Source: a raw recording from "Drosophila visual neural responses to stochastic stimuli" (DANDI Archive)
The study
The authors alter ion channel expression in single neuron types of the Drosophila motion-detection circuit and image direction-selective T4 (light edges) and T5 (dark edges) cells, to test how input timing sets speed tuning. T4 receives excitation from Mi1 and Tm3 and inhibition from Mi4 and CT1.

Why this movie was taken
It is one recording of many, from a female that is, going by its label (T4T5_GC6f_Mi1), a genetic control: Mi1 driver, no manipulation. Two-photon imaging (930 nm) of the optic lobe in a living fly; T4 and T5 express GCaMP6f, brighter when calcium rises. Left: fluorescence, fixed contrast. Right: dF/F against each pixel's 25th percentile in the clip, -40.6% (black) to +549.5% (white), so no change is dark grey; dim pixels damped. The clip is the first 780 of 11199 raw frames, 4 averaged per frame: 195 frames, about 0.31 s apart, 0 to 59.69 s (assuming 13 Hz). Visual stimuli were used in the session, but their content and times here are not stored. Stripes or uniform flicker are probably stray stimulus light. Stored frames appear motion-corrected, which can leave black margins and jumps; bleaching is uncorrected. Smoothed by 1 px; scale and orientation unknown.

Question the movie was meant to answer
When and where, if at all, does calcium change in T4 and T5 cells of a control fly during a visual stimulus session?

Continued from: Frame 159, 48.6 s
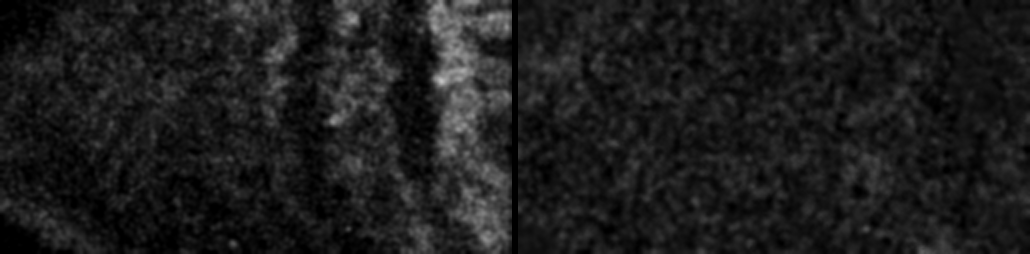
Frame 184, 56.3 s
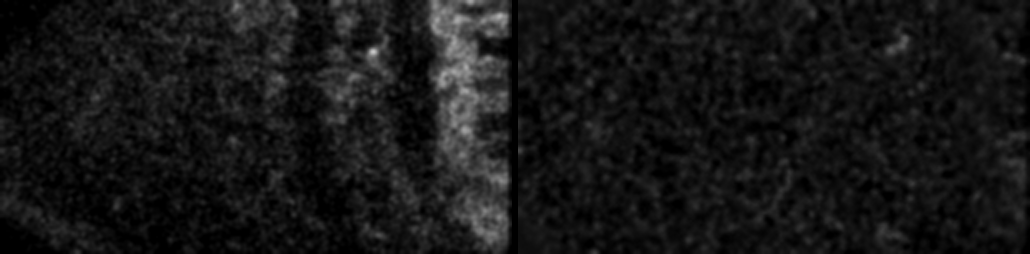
The T4 and T5 cells give one small, local response and then rest again. From 49.2 s two neighbouring boutons in the upper part of the near strip rise, reaching about +90% by 49.8 s, with a similarly weak rise at the inner band's lowest end. They weaken to a diffuse patch by 51.1 s and are at baseline by about 51.7 s. A few cells were probably depolarized briefly, then cleared their calcium; with so few sites active, this could be a weak or nonpreferred stimulus, or spontaneous input. The thin neurites faintly visible in the fan at 51.1 s may be axons of active cells.

The arbor is then quiet until about 53.8 s, when one small spot low in the inner band rises weakly and persists through 56.3 s. From 55.7 s a small clump in the upper inner band, on the side facing the cell bodies, brightens in both fluorescence and dF/F. These are isolated sites, perhaps single boutons with spontaneous calcium entry or the first terminals of a new response. The cell-body layer's outlines stay almost unchanged, so movement is an unlikely cause.

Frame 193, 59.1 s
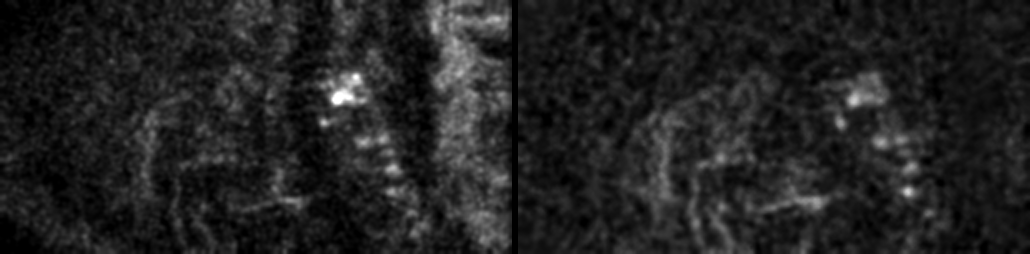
The T4 and T5 cells build a new response over about two seconds, neighbouring processes joining in sequence. From 56.6 s calcium rises at a spot low in the far strip, reaching about +255% at 57.5 s, when the inner band's lower end peaks at +180%. An arching neurite follows by 57.8 s, and further arches farther from the bands appear at 58.5 and 59.1 s. These nested processes are probably axons from adjacent retinotopic columns, so an edge may be driving them in turn.

In the inner band, the lower end weakens by 58.2 s, then a cluster higher up rises at 58.5 s and strongly by 59.1 s. A row of boutons below it lights up bead by bead from its upper end, the first at 58.5 to 58.8 s and the lower ones mostly by 59.1 s. Activity is thus advancing toward the lower end, though the band's lower end had fired first. A straight neurite also lights up from 58.8 s into a near-strip clump, as expected of an axon feeding its terminal.

The clump seen at 56.3 s fades by 58.5 s, so it was probably a separate local event. The cell-body layer is steady, so these thin neurites report active cells rather than movement.

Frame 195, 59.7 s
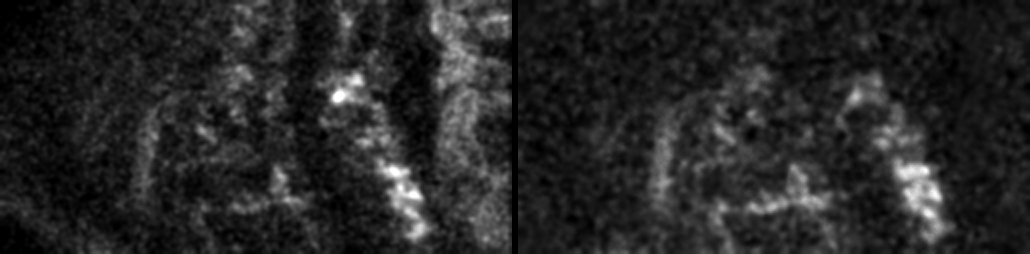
The T4 and T5 response strengthens and shifts down the inner band, as terminals toward its lower end take up calcium faster than earlier ones recover. The upper cluster holds through 59.4 s, then dims slightly. A bouton near the lower end rises to about +220% at 59.4 s, and by 59.7 s the separate beads below the middle have merged into strong, partly ring-shaped clumps at +315 to +355%, probably as more terminals fill the gaps around unlabelled profiles. This order fits an edge reaching successive retinotopic columns, although growing drive to all of them with unequal delays remains possible. The direction matches that near 34.8 and 47 s.

In the faint strips, the straight neurite becomes a thicker beaded row with an active clump beside it, probably boutons of co-driven cells. The outermost arch persists while the inner arches fade. The cell-body layer is unchanged in outline and brightness, so the imaged plane is steady; no soma has risen, perhaps because somatic calcium lags behind the terminals. The clip ends before this response recovers.

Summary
T4 and T5 compare differently timed inputs, so an edge moving in the preferred direction depolarizes them and opens calcium channels; GCaMP6f reports the calcium. Here they alternated rest with brief, local responses. A first transient peaked at 0.3 s and was over by about 1.5 s. Activity resumed near 9 s, peaked at 12.0 s and collapsed by 13.2 s. Later responses ran from about 23.4 to 30 s, 32.6 to 37 s and 45.8 to 48.6 s, with a small one near 50 s and another building from about 57 s at the clip's end. The longest pause ran from about 39 to 45.5 s. Activity occupied the inner band, two fainter parallel strips and thin processes, probably terminals in several lobula plate layers and the axons feeding them, and it often shifted along a strip as if successive retinotopic columns were driven.

The outer band is probably the cell-body layer: it has ring-shaped profiles with dark centres, and T4 and T5 somata lie in the lobula plate cortex (PMC6797552). It responded little, but one small profile rose to about +150% at 12.6 s and decayed over several seconds, and one soma reached about +85% at 34.5 s. The dim region beyond the strips is probably fibres entering the chiasm rather than dendrites.

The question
The movie answers this largely. Calcium clearly changes, repeatedly and locally: 12.0, 33.8–34.8, 46.5 and 59.1–59.7 s show strong rises in the inner band, accompanied to varying degrees by the faint strips and thin neurites. The frames at 15–19.7 and 40–45 s show near-rest. The cell-body layer kept its outlines during nearly all responses, so these are calcium changes, not movement; the one clear plane shift is at 26.5–27.7 s.

The responses are very probably visual. Four other flies of the dataset, three of them controls, also respond most strongly around 11–12, 23–25, 34–35 and 46–47 s after their recordings start, as a shared stimulus schedule would produce. The movie still cannot say which stimulus caused each rise, separate T4 from T5, or measure direction or speed tuning, because stimulus contents and cell identities are missing. One control fly also cannot show what changing Mi1 would do.

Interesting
1. Responses near 12, 34 and 59 s used overlapping sets of terminals, and the early one near 11.7 s closely resembled that at 59.7 s; those near 24 and 47 s shared other sites. This could be the same stimuli returning at intervals of roughly 23 s. I am fairly sure of the recurrence and of stimulus locking, unsure of the stimuli. Test: align to stimulus records and image in darkness.

2. Activity moved toward the lower end in the near strip at 34–35 s and in the inner band at 34–35, 47 and 59 s, but away from it at 11.4–12.0 and 24 s, mainly on the inner band's side facing the cell bodies and, near 24 s, in the far strip. Layers with opposite preferred directions could explain this, although the paths overlap at the lower end. Confidence: moderate. Test: show single edges in known directions, map receptive fields and image with layer-specific drivers.

3. The raised profiles in the cell-body layer peaked about when or after the terminals had begun to fall, were far weaker and decayed over seconds. Calcium may enter or spread into somata late and be cleared slowly there. I am fairly sure of the lag, less sure that these are single cell bodies. Test: image somata and terminals of sparsely labelled cells together.

